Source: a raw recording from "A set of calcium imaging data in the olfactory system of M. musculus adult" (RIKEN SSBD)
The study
The authors use two-photon GCaMP imaging in living adult mice to record olfactory sensory neurons, their axon terminals in olfactory bulb glomeruli, and mitral/tufted cells, and compare activity during nasal airflow and during odors.

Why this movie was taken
It is trial 4 at airflow rate 200 (probably mL/min) in field posterior2, one of a set of repeated trials at several rates (50, 200 and 300 are listed). It shows sensory neuron axon terminals in glomeruli; the GCaMP variant is not recorded. Both panels show the same 509 x 509 µm field, 1.99 µm per pixel. Left: fluorescence in gray, lightly smoothed. Right: dF/F against the mean of 0-9 s, blurred by 4 µm: black no change, red +12%, yellow +32%, white +60% or more, blue -10%, cyan -20%. 104 frames, 0.429 s apart, 0.0 to 44.2 s of a 45 s recording, as a 3-frame running mean. Airflow times are not recorded; onset near 13 s is only inferred from other sampled trials, and the end is unknown. Sniff cycles cannot be resolved, and fast flicker or banding may be aliasing. Motion and bleaching are not corrected; detector offset is not subtracted.

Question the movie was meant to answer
Does the calcium signal in sensory neuron terminals change during nasal airflow at this rate, and if so where and when?

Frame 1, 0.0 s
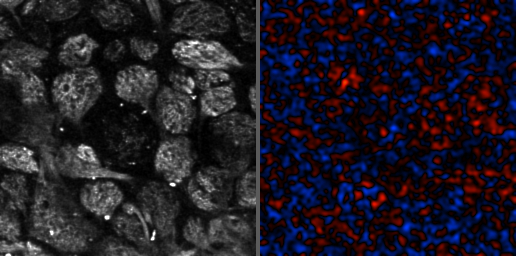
Olfactory sensory neurons in the nose send axons to the bulb surface, where axons carrying the same odorant receptor converge into one glomerulus and release glutamate onto mitral, tufted and periglomerular cells. Here those terminals, filled with GCaMP, form dozens of rounded, mottled glomeruli; the small unlabelled gaps inside them are probably postsynaptic dendrites, cell bodies or capillaries. Tapering fibre bundles between some glomeruli look like axon fascicles running in to their targets. Resting fluorescence differs between glomeruli, and a large central one is very dim, but indicator amount, resting calcium and depth all contribute, so brightness alone does not rank activity.

When spikes reach a terminal, voltage-gated channels admit calcium, which triggers release and brightens GCaMP. Other work shows that many sensory neurons also respond to air pressure, using the same cAMP cascade as for odors, so airflow without added odor may drive some glomeruli. This trial tests which ones.

At present the terminals are in the pre-airflow baseline. Their dF/F is a fine mix of small rises and falls that mostly ignores glomerular borders, as expected from noise. A slightly raised patch over one large upper-left glomerulus could be weak spontaneous or breathing-related input, but one frame cannot establish that.

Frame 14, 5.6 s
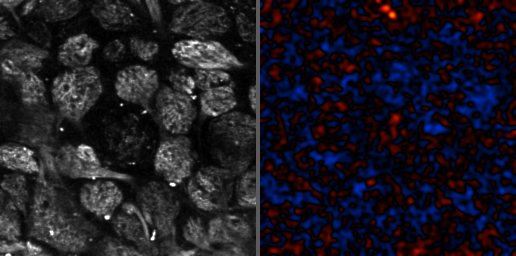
The sensory neuron terminals stay in their pre-airflow state, with no glomerulus showing a sustained calcium rise. The glomeruli keep their shape and resting brightness, so the tissue is stable enough for a later response to be compared with this baseline.

The large upper-left glomerulus that looked raised at first fell slightly below baseline within two seconds, then hovered around it, so that early patch was not a lasting activation. A rounded glomerulus right of the dim central one was faintly raised near 2.6 s, and part of it sits about 10% low by the end, as does a neighbour. Swings that roughly follow glomerular borders could reflect shared spontaneous or breathing-linked input to converging axons, probably undersampled here, but they barely exceed the noise. The small hot spot beside a top-edge glomerulus was low at 3.9 s and covers only a fraction of a glomerulus, so slight tissue movement or blood flow is likelier than receptor-driven firing.

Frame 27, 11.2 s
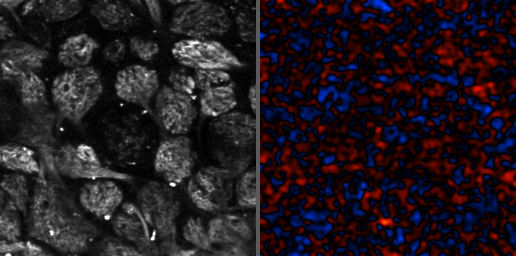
The sensory neuron terminals remain at rest: no glomerulus develops a calcium rise that fills its territory and lasts. The comparison window ended at 9 s, so the last frames test it independently, and fluorescence has not clearly drifted up or down since then.

The lower part of the rounded glomerulus right of the dim central one, low at 5.6 s, is slightly raised around 9.4-10.3 s and unremarkable again by 11.2 s. The hot spot at the top edge has likewise turned low. Such reversals in parts of glomeruli favour noise or slight tissue movement over sustained receptor-driven firing, though weak spontaneous release cannot be excluded. Faint horizontal bands cross glomeruli and the gaps between them, so they probably come from scanning, perhaps with breathing movement, rather than from converging axons.

These terminals therefore show no detectable sustained airflow-related input yet, consistent with the inferred onset near 13 s.

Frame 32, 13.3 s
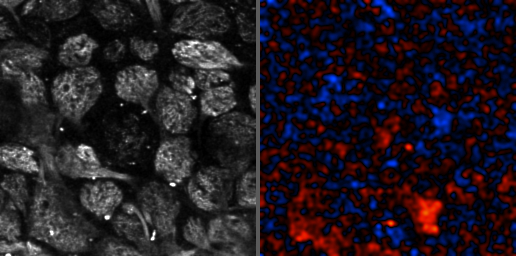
Sensory neuron terminals in a few glomeruli now begin to take up calcium together, the first change in this trial that follows recognisable territories. By 13.3 s, GCaMP rises by roughly 10% in the lower part of a dim lower-right glomerulus, while its upper part has barely changed, and by only 3-4% in the large lower-left one, strongest along its lower edge. Both were near baseline at 12.9 s, apart from a small spot in the first. The change is therefore abrupt, though the running mean blurs its start by about a frame.

Near-simultaneous rises in separate glomeruli, while most neighbours stay flat, argue against a global brightness or movement artifact. They fit airflow starting near the inferred 13 s and exciting some receptor populations more than others, by pressure or by trace odor in the air; spontaneous or breathing-linked input is not yet excluded. The very dim central glomerulus has a faint partial rise that remains uncertain. A low patch in the glomerulus to its right predates the step, at 12.0 s, so it is not clearly airflow-driven suppression.

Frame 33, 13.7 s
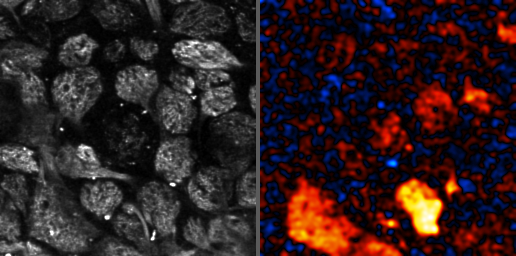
Sensory neuron terminals are now taking up calcium strongly, and more glomeruli have joined. In the dim lower-right glomerulus, GCaMP climbs within one frame from about 10% at most to 25-45%, filling nearly the whole territory but staying strongest in its lower part. The large lower-left glomerulus reaches roughly 12-20%, and another at the bottom edge also rises to about 15%. Converging axons are probably firing together, opening terminal calcium channels; the running mean spreads out what may be a steeper step.

Weaker rises of about 5-15% now appear in the rounded glomerulus up and right of the dim central one, in its right-hand neighbour and at the upper-right edge. The rounded one held the low patch noted at 13.3 s, so suppression there now looks unlikely. The dim central glomerulus's partial rise persists, making real input more plausible.

Many neighbours remain flat, so this is a graded, glomerulus-specific response, consistent with airflow onset. Receptor populations may differ in sensitivity to pressure or trace odor, but the weaker groups' later appearance could simply reflect crossing the noise later.

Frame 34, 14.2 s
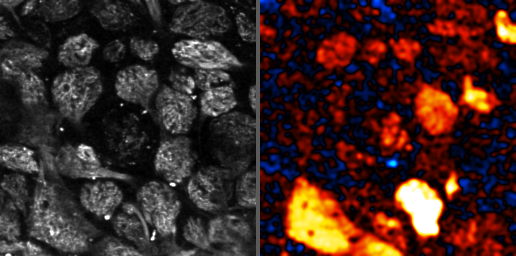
The sensory neuron response is still growing and recruiting more glomeruli. Terminals in the lower-right glomerulus now reach or exceed 60%, the top of the scale, so differences inside it can no longer be read. The lower-left glomerulus climbs to about 25-40%, those at the bottom and upper-right edges reach about 30%, and a narrow sliver of terminals just right of the lower-right glomerulus joins them.

The rounded glomerulus rises from a patchy 5-10% to about 15-20% across nearly its whole territory, as expected when converging axons sharing a receptor are driven together. Small unlabelled gaps in the responding glomeruli rise less, consistent with elements lacking GCaMP. The dim central glomerulus strengthens but only in part.

Three glomeruli in the upper row now show weak rises of about 10%, while the large one just below stays nearly flat, so selectivity persists. Receptor populations probably differ in sensitivity to flow or trace odor. This three-frame climb could still be one step smeared by averaging, so it does not prove sequential recruitment.

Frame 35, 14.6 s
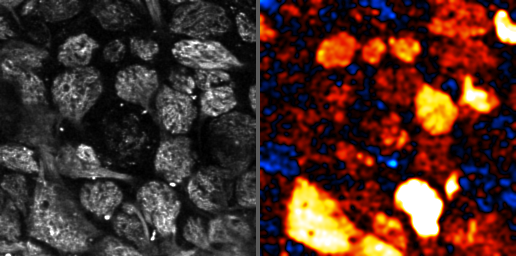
Sensory neuron terminals are still accumulating calcium, and the response is spreading across the upper half of the field. The three upper-row glomeruli go from about 10% to 15-25% and fill their territories. The rounded glomerulus passes 30%, and its right-hand neighbour reaches about 50% or more in its core. The large top-edge glomerulus near the upper-right corner and the elongated one below it now rise by roughly 8-15%.

A single step smeared by three-frame averaging should have levelled off by 14.2 s, so that explanation alone no longer fits. Successive airflow- or breath-driven bursts probably add calcium faster than terminals clear it, with indicator kinetics slowing the climb further.

The upper row gains much of its signal now, while the dim central glomerulus's partial rise has stalled, so glomeruli differ in time course as well as size. Receptor sensitivity or when air reaches their region of the nose could explain this. The large upper-left glomerulus remains nearly flat.

A few territories start the opposite way: terminals in the left-edge and right-edge glomeruli and in the upper-left corner slip to about -4 to -6%, within about a second of the first rises.

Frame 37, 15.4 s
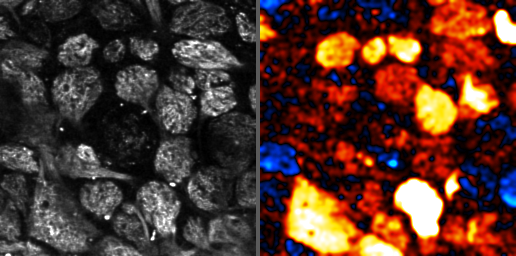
Sensory neuron terminals now diverge: the strongest early responders are levelling off while later ones keep gaining calcium and several territories fall further below baseline. The lower-left and rounded glomeruli gain little, suggesting calcium entry there is nearing balance with clearance; the lower-right one is off the dF/F scale, but its raw fluorescence is also flattening. The three upper-row glomeruli climb steadily to about 25-45%, so their receptor populations are probably driven more slowly or later. The glomerulus below the row's right end now rises by about 10-12% across its territory, whereas the large upper-left one gains only a weak patch.

The bright left-edge glomerulus deepens to about -7% throughout, and the right-edge one and a territory in the upper-left corner fall in parallel to about -10%. Such territory-wide drops could reflect reduced tonic firing or presynaptic inhibition from periglomerular cells, known to limit terminal calcium; slight tissue displacement remains possible, while bleaching should not pick out single glomeruli within a second or two.

The dim central glomerulus's partial rise is fading, weakening the case for sustained input there.

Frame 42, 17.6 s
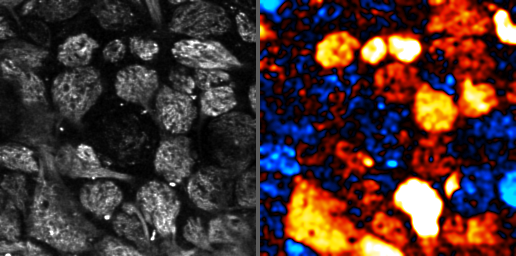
The sensory neuron terminals pass from a common rise to separate courses: several early responders lose calcium while others hold or still gain. The large lower-left glomerulus slips gradually from just over 40% to 25-30%, and the rounded glomerulus and its right-hand neighbour weaken too, but the bottom-edge glomerulus holds above 50%. In the upper row, the right-hand glomerulus approaches 60%, the middle one climbs from about 35% to 50% and the left one holds. This divergence argues against airflow simply stopping. Early-responding neurons may be adapting, since calcium feedback desensitises their cAMP cascade, or periglomerular cells may be limiting calcium entry at their terminals. The lower-right glomerulus stays off scale, though its raw fluorescence begins to ease.

The drops deepen unequally: the right-edge glomerulus and the upper-left corner approach the -20% bottom of the scale, the left-edge one reaches about -10%, and the one beside the right-edge glomerulus only about -5%. Much of the centre, including the dim glomerulus, the large upper-left one and gaps between them, also sinks just below baseline. Because this weaker fall ignores borders, and the tissue shifts by a fraction of a micrometre over these seconds, slow focus drift, lost out-of-focus light or blood-volume change is likelier than inhibition there, and may contribute to the deeper drops.

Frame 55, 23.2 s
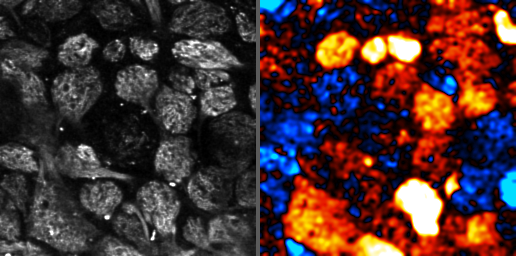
Most responding terminals still hold raised calcium, but the response has settled into a slow decline, much gentler than its rise. In the large lower-left glomerulus, GCaMP stays level until about 19 s, then sags to just under 20%; the rounded glomerulus and its right-hand neighbour also fade to about 20-28%. The upper row's left and right glomeruli nearly hold their level, and the middle one slips slightly, while a glomerulus near the lower-right corner keeps gaining until about 21-22 s. Input therefore probably continues, with adaptation of the cAMP cascade or presynaptic inhibition trimming it to different degrees. Airflow ending would more likely bring a common decline. The lower-right glomerulus stays off scale, but its raw fluorescence has lost almost a third of its peak rise, so it sags too.

Meanwhile the large upper-left glomerulus sinks slowly to about -3 to -4%, and the small glomerulus just above the rounded one darkens to about -10%. These drops follow glomerular borders better than before, so reduced tonic firing becomes more plausible there. Inhibition spreading from active neighbours is less certain, since other work finds that GABA-B control of sensory terminals acts largely within a glomerulus [PMC7335155]. The dim tissue above the left-edge glomerulus falls too, so focus drift or blood-volume change still cannot be excluded.

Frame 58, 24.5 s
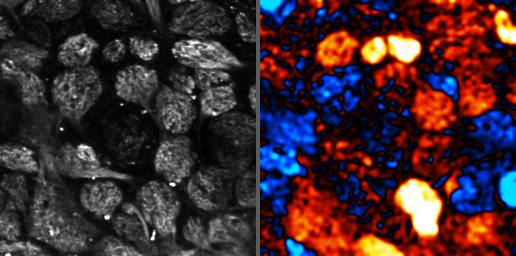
Responding terminals now lose calcium together and faster than during the slow sag before 23 s, as if sensory drive has weakened across receptor populations. Between 23.6 and 24.5 s, GCaMP falls in the large lower-left glomerulus from about 17% to roughly 10%. The rounded glomerulus and its right-hand neighbour drop from 20-25% to about 15%, and the upper row's left glomerulus, which had been holding, slips to just under 20%. The right one of that row also loses ground in raw fluorescence, the bottom-edge and upper-right-edge glomeruli fall by about a quarter, and the lower-right glomerulus begins to leave the top of the scale along its upper part.

This shared decline fits airflow ending about 10-11 s after the inferred onset, with terminals pumping out calcium and slow indicator unbinding stretching the fall. A lull between breath-driven bursts would look the same so far.

Glomeruli below baseline neither recover nor clearly deepen, which argues against global dimming. If drive has stopped, their lack of rebound gives no support yet to airflow-linked inhibition; drift could sustain them.

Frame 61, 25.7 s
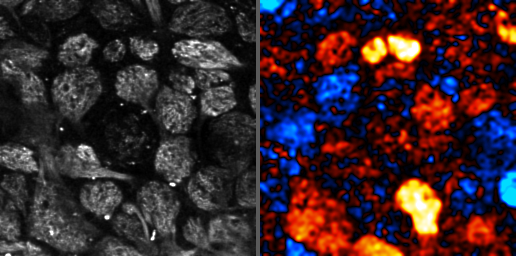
The sensory neuron terminals continue to lose calcium, and some glomeruli that had dropped below baseline now start to recover, which suggests that drive has weakened. The lower-right glomerulus comes back on scale over about a second, to roughly 40-50%. The upper row's left glomerulus drops to about 10%, the upper-right edge one fades to about half its earlier level, and the weakly driven glomeruli near the upper-right corner return close to baseline. The row's middle and right glomeruli fall much less, and the lower-left one stops falling, so clearance may be slower there or some input persists.

The left-edge glomerulus, the one beside the right-edge glomerulus and the small one above the rounded glomerulus all move back toward baseline. This revises the lack of rebound noted at 24.5 s: bleaching would not reverse, so airflow-linked presynaptic inhibition or reduced tonic firing gains support there, although tissue shifting back into focus could look similar. The large upper-left glomerulus instead sinks further, to about -7%, and becomes more uniformly low, and the right-edge one does not recover from near the bottom of the scale, so these drops may differ in cause or timing.

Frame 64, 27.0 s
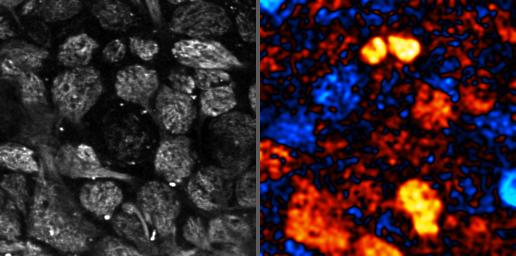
Sensory neuron terminals keep clearing calcium at very different rates, while the left-edge glomerulus, suppressed during the response, now rises above its pre-airflow baseline. Its signal passes from a mix of highs and lows averaging just below baseline at 25.7 s to about +5-12% across most of its territory by 27.0 s. The overshoot argues further against bleaching and could reflect release from presynaptic inhibition or a delayed burst of firing. Both halves of the territory climb together while the tissue moves sideways by well under a micrometre, so lateral displacement is an unlikely explanation, though a change in depth remains possible.

Among responders, the upper row's left glomerulus fades almost to baseline and the upper-right edge one weakens, whereas the row's middle and right glomeruli dim only slightly. The lower-right one eases to roughly 25-35%, and the lower-left one stays near 13%. Such differences probably reflect residual input or receptor-cascade shut-off, since indicator unbinding alone should be more uniform.

The large upper-left and right-edge glomeruli stay low, so recovery is not shared by all suppressed terminals.

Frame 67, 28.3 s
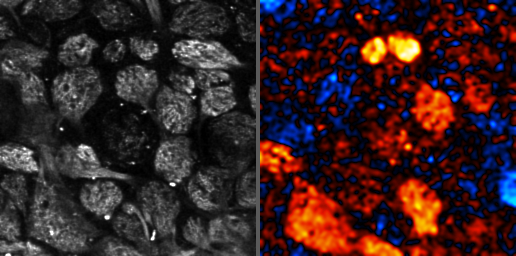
The terminals now split in direction: some responders still clear calcium, while much of the left side drifts upward. GCaMP in the lower-right glomerulus declines steadily from about 30% to just under 20%, and the upper row's middle glomerulus dims a little, but the row's right one nearly holds and the rounded one edges up from about 12% to 15%. The large lower-left glomerulus regains little, from about 13% to 14%, so its terminals may still receive weak input, breath-driven or spontaneous.

The large upper-left glomerulus finally starts back toward baseline, first along its margins, and the right-edge one becomes slightly less low. Bleaching is therefore unlikely to explain either drop, whereas waning presynaptic inhibition or returning tonic firing could. However, the dim tissue above the left-edge glomerulus recovers alongside them, as returning focus or blood volume would produce, and that could also lift the lower-left signal.

The left-edge glomerulus extends its overshoot to about 15%. That persistence over more than a second makes noise unlikely but does not separate rebound firing from a change in focus.

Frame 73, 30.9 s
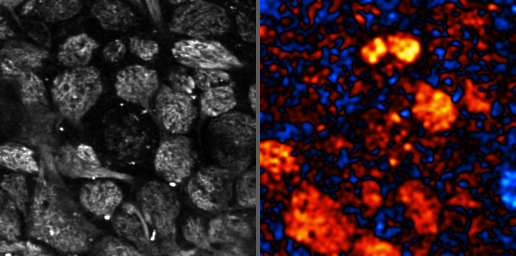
Calcium clearance now dominates in the glomerulus that responded most, while other terminals still seem to receive some drive. In the lower-right glomerulus, GCaMP falls steadily across the territory from just under 20% to about 9%. The upper row's middle and right glomeruli lose proportionally less and stay highest, and the lower-left one gives back its small rise. The rounded glomerulus instead continues a slow climb, from about 10% just after the shared fall to 17-18%, and its right-hand neighbour firms slightly. Slow indicator unbinding cannot produce a rise, so weak breath-driven or spontaneous input probably persists there, unless the tissue moved.

The large upper-left glomerulus returns nearly to baseline, as expected if presynaptic inhibition or reduced tonic firing is ending, but the dim tissue above the left-edge glomerulus recovers too, so focus or blood volume remains possible. The right-edge glomerulus is still low but has recovered to about -11%, and the left-edge overshoot holds.

In the dim central glomerulus, the signal stays weak, about 4-5%, while a few puncta stand out, and part of the glomerulus left of the lower-right one rises beside a darkening patch. Both suggest slight displacement more than new receptor input.

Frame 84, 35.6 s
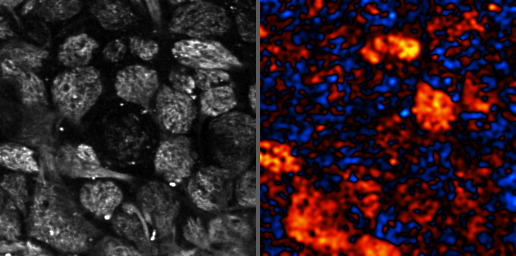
Sensory neuron terminals in the strongest responder have almost finished clearing calcium, while several other glomeruli hold a plateau. In the lower-right glomerulus, GCaMP slides from about 9% to scattered remnants by 32.6 s and lies close to baseline at 35.6 s. The upper row's middle glomerulus stays above 20% until about 34 s, then drops to roughly 13%; its right-hand partner declines more gradually, to about 22%, and remains the brightest.

The rounded and bottom-edge glomeruli stay raised by about 15%, and the rounded one's right-hand neighbour by 8-10%. GCaMP unbinding normally takes at most a few seconds, so if airflow ended near 24 s, these terminals probably still receive breath-driven or spontaneous input, unless tissue has shifted. The lower-left glomerulus fades slightly on both sides, its lower-left part keeping about 13% against 7% in the far right part. This preserves a gradient present since the peak of the response, so it probably reflects uneven axon density or more than one glomerulus there rather than a new local change.

The left-edge overshoot persists and the right-edge drop shallows, which still fits waning inhibition or returning focus. The dim central glomerulus's puncta fade, leaving no sustained strong response there.

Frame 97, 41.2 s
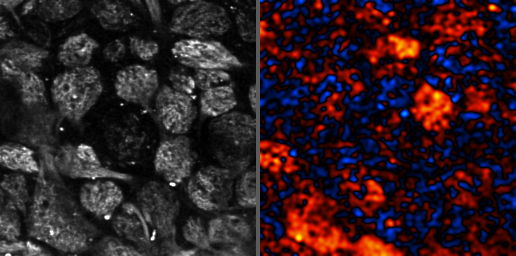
Most responding terminals are settling slowly toward rest, but a few still hold raised calcium long after the shared fall near 24 s. In the upper row, the middle glomerulus fades from about 13% to 7%, while its right-hand partner declines less, to roughly 18%. The rounded glomerulus holds near 15-17% and slips only at the end; its right-hand neighbour stays near 7-10%, and the bottom-edge glomerulus near 15%. The lower-right one, the strongest responder, stays close to baseline. So response size does not predict persistence, and the lingering signals probably reflect breath-driven or spontaneous input, or slow shut-off of the cAMP cascade in some receptor populations.

The right-edge glomerulus returns to baseline by about 38 s, and the left-edge overshoot weakens to about 10%. Both fit a passing change in inhibition or tonic firing, or returning focus.

The glomerulus left of the lower-right one stays weakly raised, by about 8-10%, along its right side only. Axons sharing a receptor should rise across the territory, so slight displacement is likelier.

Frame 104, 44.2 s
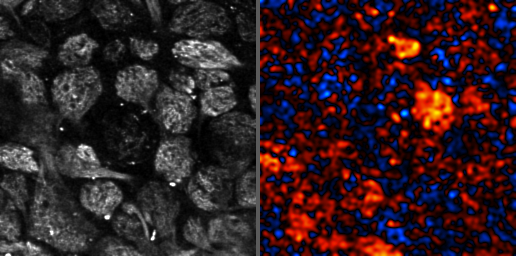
The sensory neuron terminals end the recording mostly near rest, though a few glomeruli still hold raised calcium. The large lower-left glomerulus continues its slow fade, from about 8% to 6%, breaking into patches, and the upper row's middle one comes close to baseline. The row's right glomerulus and the rounded one keep about 15-20%, and the bottom-edge one about 15%, some 20 s after the shared fall; indicator kinetics alone would not explain this, so weak ongoing input or displacement remains likely.

In the glomerulus left of the lower-right one, the rise spreads from its right side across most of the territory by about 43 s, then eases. That weakens my displacement explanation at 41.2 s and makes weak shared input to its axons, probably spontaneous or breathing-related, more plausible. The left-edge overshoot is patchier but still about 10%.

Overall, calcium rose from about 13 s in selected glomeruli with different sizes and time courses. Airflow is the likely cause, but its timing is inferred, and the drops elsewhere remain less certain.

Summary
Olfactory sensory neurons sharing one receptor send their axons to a common glomerulus, so each territory reports one receptor population's input as terminal calcium. At rest, until about 13 s, no glomerulus showed a sustained territory-wide rise. At 13.3-13.7 s, terminals in the lower-right and large lower-left glomeruli abruptly took up calcium, joined weakly by others. The three upper-row glomeruli climbed more slowly, reaching about 25-45% by 15.4 s, as early responders levelled off. A slow sag followed, probably adaptation or presynaptic inhibition. Near 24 s responders fell together, as if drive weakened, then cleared calcium at different rates: the lower-right glomerulus was near baseline by 35.6 s, while the rounded glomerulus and the upper row's right one remained raised by 15-20% at 44.2 s. Several territories, notably at the left and right edges and in the upper-left corner, dropped below baseline within about 1-2 s of onset and later recovered, the left-edge one overshooting. Their cause is unresolved.

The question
Very probably yes. Calcium clearly changes in terminals: the 0.0 s frame shows only noise, 13.7 s shows selected territories rising, and 23.2 s shows a broader pattern with lower-left, lower-right, upper-row, rounded, bottom-edge and upper-right-edge glomeruli raised beside flat or lowered neighbours. The rise starts near 13 s, weakens from about 24 s (28.3 s frame) and is mostly gone by 44.2 s. Two other trials at this rate and one at 300 repeat the same map, the 13 s onset, the fall near 24 s and the drops, so a chance spontaneous event is very unlikely. In one trial at 50, the lower-left and rounded glomeruli rose at least as high but most responses faded by about 20 s, hinting that flow shapes duration; one trial cannot establish that. Airflow remains an inferred cause, because neither its onset nor its end was recorded and there is no no-flow trial. The movie cannot separate pressure from trace odor. Other work reports airflow-evoked responses in about half of glomeruli [PMC13116878]. Detector offset and scale saturation also prevent ranking glomeruli by true response size.

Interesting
The three adjacent upper-row glomeruli rise late together, but the left one decays by about 27 s while its partners persist. Shared nasal location or receptor sensitivity might set onset, and receptor-specific shut-off the decay. The timing is fairly certain and recurs in repeat trials; the cause is speculative. Faster imaging with recorded flow and breathing would test it.

The strongest responder empties while the rounded glomerulus stays raised some 20 s after the shared fall. It even climbs again, from about 10% at 25 s to 17% at 31 s, which indicator kinetics cannot do. This suggests continuing input or slow cascade shut-off; I am moderately confident, since the tissue stays displaced by about a third of a micrometre. Motion-corrected, longer recordings with naris occlusion would help.

The left-edge glomerulus falls during the response, then overshoots from about 26 s. Release from inhibition or altered tonic firing could explain it; a stable basal activity that leaves room for decreases is known in these glomeruli [PMC13116878]. The fall repeats across trials, and the overshoot in most, so random drift is unlikely, but confidence in the cause is low because airflow-locked movement, focus or blood volume could mimic it. A calcium-insensitive second fluorophore would check for artifact, and locally blocking GABA-B and D2 receptors would test inhibition.

